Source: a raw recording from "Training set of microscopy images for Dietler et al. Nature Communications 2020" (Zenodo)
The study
The authors gathered phase-contrast images of live budding yeast (Saccharomyces cerevisiae, W303 background) to train YeaZ, a neural network that outlines cells. Per the general methods, cells grew in CellASIC microfluidic chips in synthetic complete medium with glucose, galactose or raffinose, and were imaged at 60x with an Orca-Flash4.0 camera.

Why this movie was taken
It is one of many recordings collected as training material, not as a test of one hypothesis. The collection includes normally growing, cell-cycle-arrested mutant and DNA-damaged cells; which kind this is, its sugar, and any treatment or stimulus time are not recorded. There are no designated controls. One greyscale channel, phase contrast; there is no fluorescent marker, and bright rims around cells are optical halos. Single panel, about 0.108 µm per pixel (inferred), so about 78 x 67 µm. Five frames in stored order, assumed to be time order; the interval, its evenness, and the start and end times are unknown, so rates cannot be measured. The field is a crop of a larger image, with one fixed contrast and no registration, so a shift of the whole field may not be cell movement.
Question for the movie: what, if anything, changes in the number, size, shape, arrangement and internal appearance of the cells across the five frames?

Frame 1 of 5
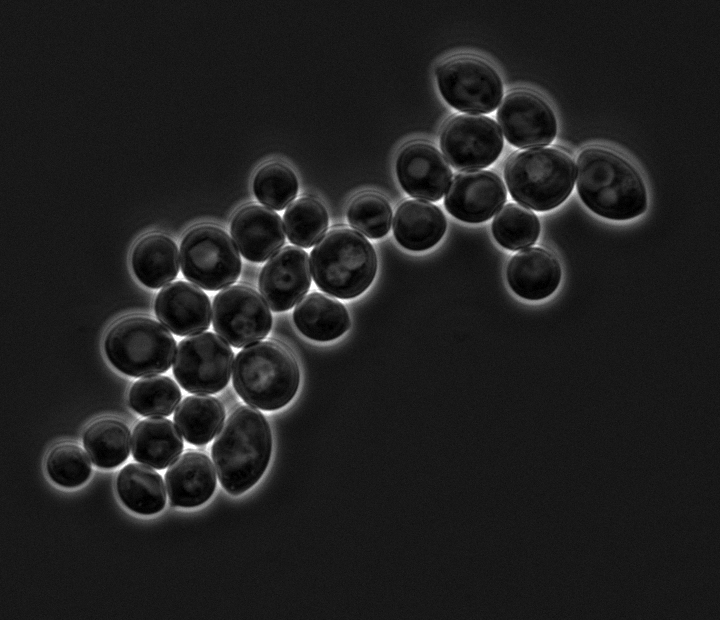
These are budding yeast, each a walled cell whose turgor pushes against a stiff glucan-mannan-chitin wall. In a normal cycle, a cell grows through G1 and commits at Start. Cdc42 then directs secretion to one cortical site, so a bud emerges there, receives a nucleus and part of the vacuole, and separates at the neck, with the daughter usually smaller than its mother. The recording asks whether these cells bud, enlarge, change shape or remodel their interiors, and the strain's condition and sugar are unknown.

About 32 cells now form two clumps joined by a narrow bridge, one or two cells wide, probably descended from a few founders. Their cytoplasm is dense and dark and their outlines are intact, so I see no sign of lysis. Paler, rounded compartments are most likely vacuoles, which are less refractile than cytoplasm; some cells have one large vacuole, others several lobes. Most cells are round to oval, about 5 to 7 µm across, and flattened where neighbours press together. A few are larger and taper to a point, including an elongated one about 9 to 10 µm long at the edge of the larger clump. That taper could reflect polarised growth or an old division site. I see no unmistakable tiny buds, but small cells touching larger ones could be attached buds or separated daughters.

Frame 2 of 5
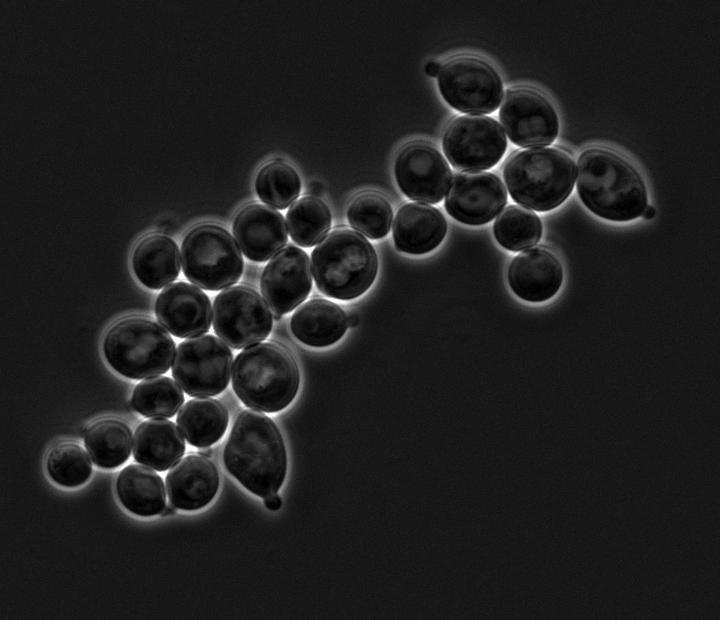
Many cells have passed Start and begun to bud within the same interval. Clear new buds, roughly 1 to 2 µm across, sit on the elongated cell at the edge of the larger clump, on a smaller cell further along the same edge, and on two cells of the other clump. Fainter bumps beside several others are probably buds out of focus. The 32 cell bodies enlarge little, by about 2% in outline area, consistent with Cdc42-directed secretion putting new wall into the buds.

Several buds emerge at the tapered ends seen earlier, so those tips probably marked polarised growth sites, although budding beside an old division site could look similar. So many buds after a frame with none obvious suggests partial synchrony, perhaps release from a G1 block, but the treatment is unrecorded.

The elongated cell has pivoted by about 30° and come away from two of its neighbours while still touching the large round cell at its blunt end. Only a faint bump lies in the gap it opened, so a push from a hidden bud is a guess. Some vacuoles look rearranged, for example from one round compartment to lobes, though focus may contribute.

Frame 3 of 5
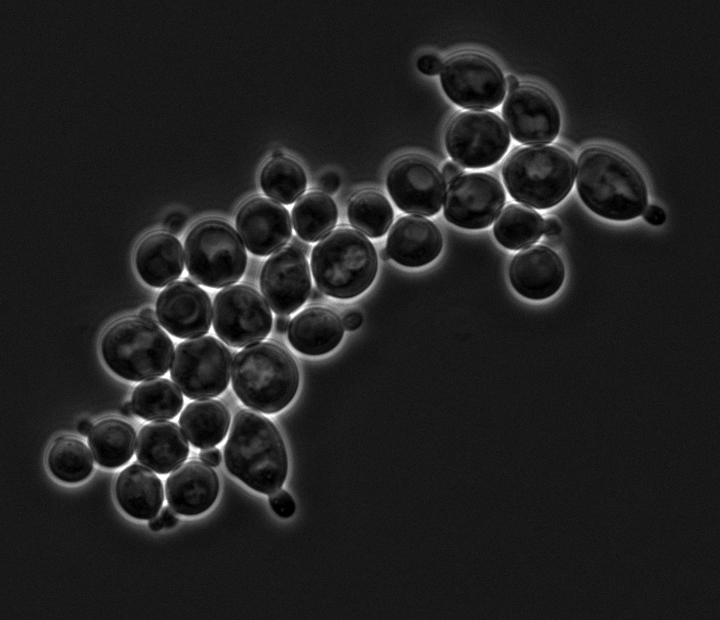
The colony has moved further into budding: at least half of the 32 cells now seem to carry a bud, and none has visibly separated. The elongated cell's bud has grown from about 2 to nearly 3 µm across, with a clear neck. Faint bumps along the clump's edge have enlarged where they were, supporting their reading as buds. Others have appeared or become recognisable in gaps between cells, where the parent is often unclear.

Mother bodies barely enlarge, so secretory vesicles, carried along actin cables in budding yeast, probably still deliver most new wall to the buds. Bud sizes, roughly 1 to 3 µm, fit partial synchrony. A G1 release remains possible, but nutrient recovery could look similar.

In the bridge, one cell shifts as a bud grows beside it, perhaps wedged aside. Vacuoles have changed shape in several cells, including the elongated one, but inheritance by buds cannot be resolved.

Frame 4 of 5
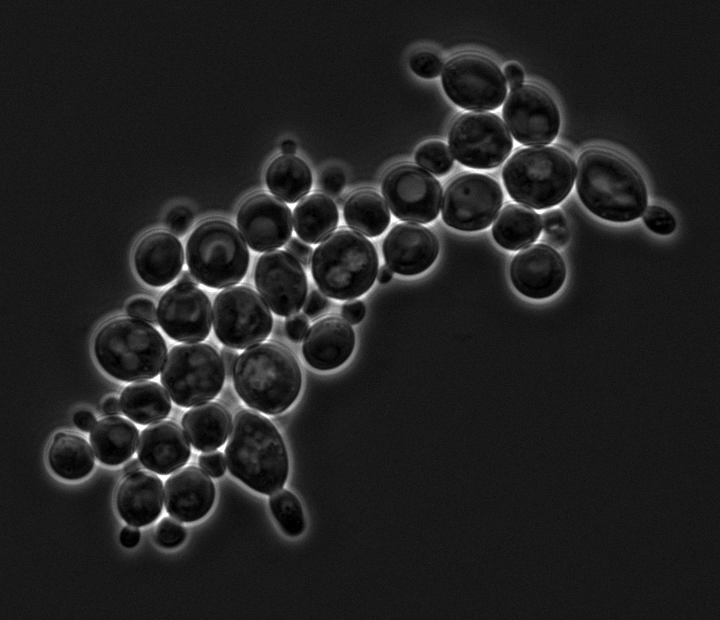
Bud growth now dominates, and late cells are still starting to bud. The elongated mother's bud has lengthened from about 3 to 5 µm and become ovoid, which fits secretion focused at the bud tip before it spreads more evenly. A bud in the bridge has roughly doubled in diameter to about 4 µm. Small new bumps on the outermost cell of the larger clump and on an interior cell widen the range of bud stages, so synchrony is only partial.

Turgor-driven bud expansion is probably prying the clump apart. One edge cell has pivoted outward, its bud still attached, as buds enlarge in the gap behind it. Two buds that lay side by side have moved apart, each now beside its own likely mother.

Mother bodies still enlarge little, and I see no clear separation. In the smaller clump, a lobed body between two cells contains two dark parts with a bright patch between them, so it is probably two small buds overlapping. The elongated mother's bud gives a better sign of organelle inheritance: a pale spot behind its dark tip may be vacuole, which in other work enters buds while they are small [PMC8627559].

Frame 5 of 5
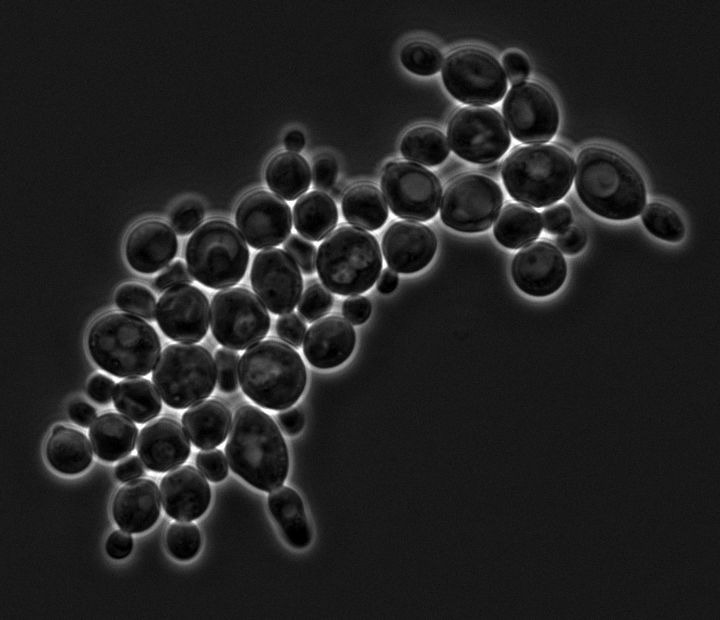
Growth stays concentrated in the buds: about 25 are now recognisable around the 32 original bodies, which still enlarge little and have gained only about 5% in outline area since the first frame. The elongated mother's bud lengthens from roughly 5 to 7 µm while widening only from about 3.2 to 3.6 µm, so secretion probably remains focused at its tip. In budding yeast, delayed mitotic-cyclin activity can prolong this apical phase [PMC2714844], but the cause here is unknown.

Crowded buds become wedge- or slab-shaped between neighbours, and one edge cell is displaced as a bud fills the gap beside it. A bud nearly 3 µm across appears beside the tapered mother, its parent unclear, and a bump about 1 µm across newly appears on a bridge cell, while the outermost cell's bump hardly grows. Budding therefore remains only partly synchronous.

The two overlapping buds in the smaller clump are now easier to tell apart, each beside a different cell, which fits two separate mothers. Pale round compartments in larger buds, including the rod-like one, are probably inherited vacuoles, and both elongated cells' vacuoles look more consolidated. I see no lysis or clear separation, so the movie shows bud growth without demonstrating completed division.

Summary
Budding yeast separates growth of the mother body from growth of the daughter. After Start, in other work, Cdc42 directs secretion to one cortical site, and turgor expands the new wall into a bud. Frame numbers are the only times available here.

In frame 1, 32 intact cells show no unmistakable buds, though several taper to a point. By frame 2 buds emerge, several from those tapered ends. By frame 3 at least half the cells seem budded, and in frames 4 and 5 buds enlarge while late cells still start. About 25 buds are recognisable by frame 5, against mother bodies that have gained only about 5% in outline area, so most new surface probably goes into buds. As buds fill the gaps, they appear to push neighbours aside, and the clump spreads. Vacuoles change between single and lobed forms in many cells, partly confounded by focus. I see no lysis and no definite mother-daughter separation.

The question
The movie answers this partly. Number: 32 bodies gain about 25 buds (frames 2 to 5), but completed division is not shown. Size: buds grow from about 1 to 2 µm to as much as 7 µm, while mother bodies change little. Shape: one bud becomes ovoid and then rod-like (frames 4 and 5), others ovoid or wedged. Arrangement: both clumps and their bridge persist, but edge cells pivot and gaps fill. Interior: many vacuoles reorganise, and larger buds gain pale compartments (frames 4 and 5), though phase contrast cannot identify them with certainty. Some buds' parents remain unclear. Without an interval, neither growth rates nor cycle duration can be measured.

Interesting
1. The near-absence of visible buds in frame 1, followed by a wave of budding from tapered tips, suggests release from G1 arrest. Pheromone washout or restored G1 cyclin are guesses; nutrient recovery is an alternative. Confidence is moderate for synchrony, low for cause. Recover the treatment record, or image Whi5 and septins through a known release.

2. One tapered mother makes a rod-like bud of about 7 µm, while the other elongated mother's bud stays ovoid at about 5 µm. Prolonged apical growth from high G1-cyclin or delayed mitotic-cyclin activity could explain this. The shape is clear, the cause uncertain. Vary cyclin expression while imaging Cdc42 activity and actin.

3. Three large, round cells keep a similar mottled pale compartment through all frames while many other cells' vacuoles change. They may be older mothers or slower-cycling cells. Confidence is low, since focus and adjacent buds complicate it. Test with a vacuole dye, bud-scar staining and lineage tracking.

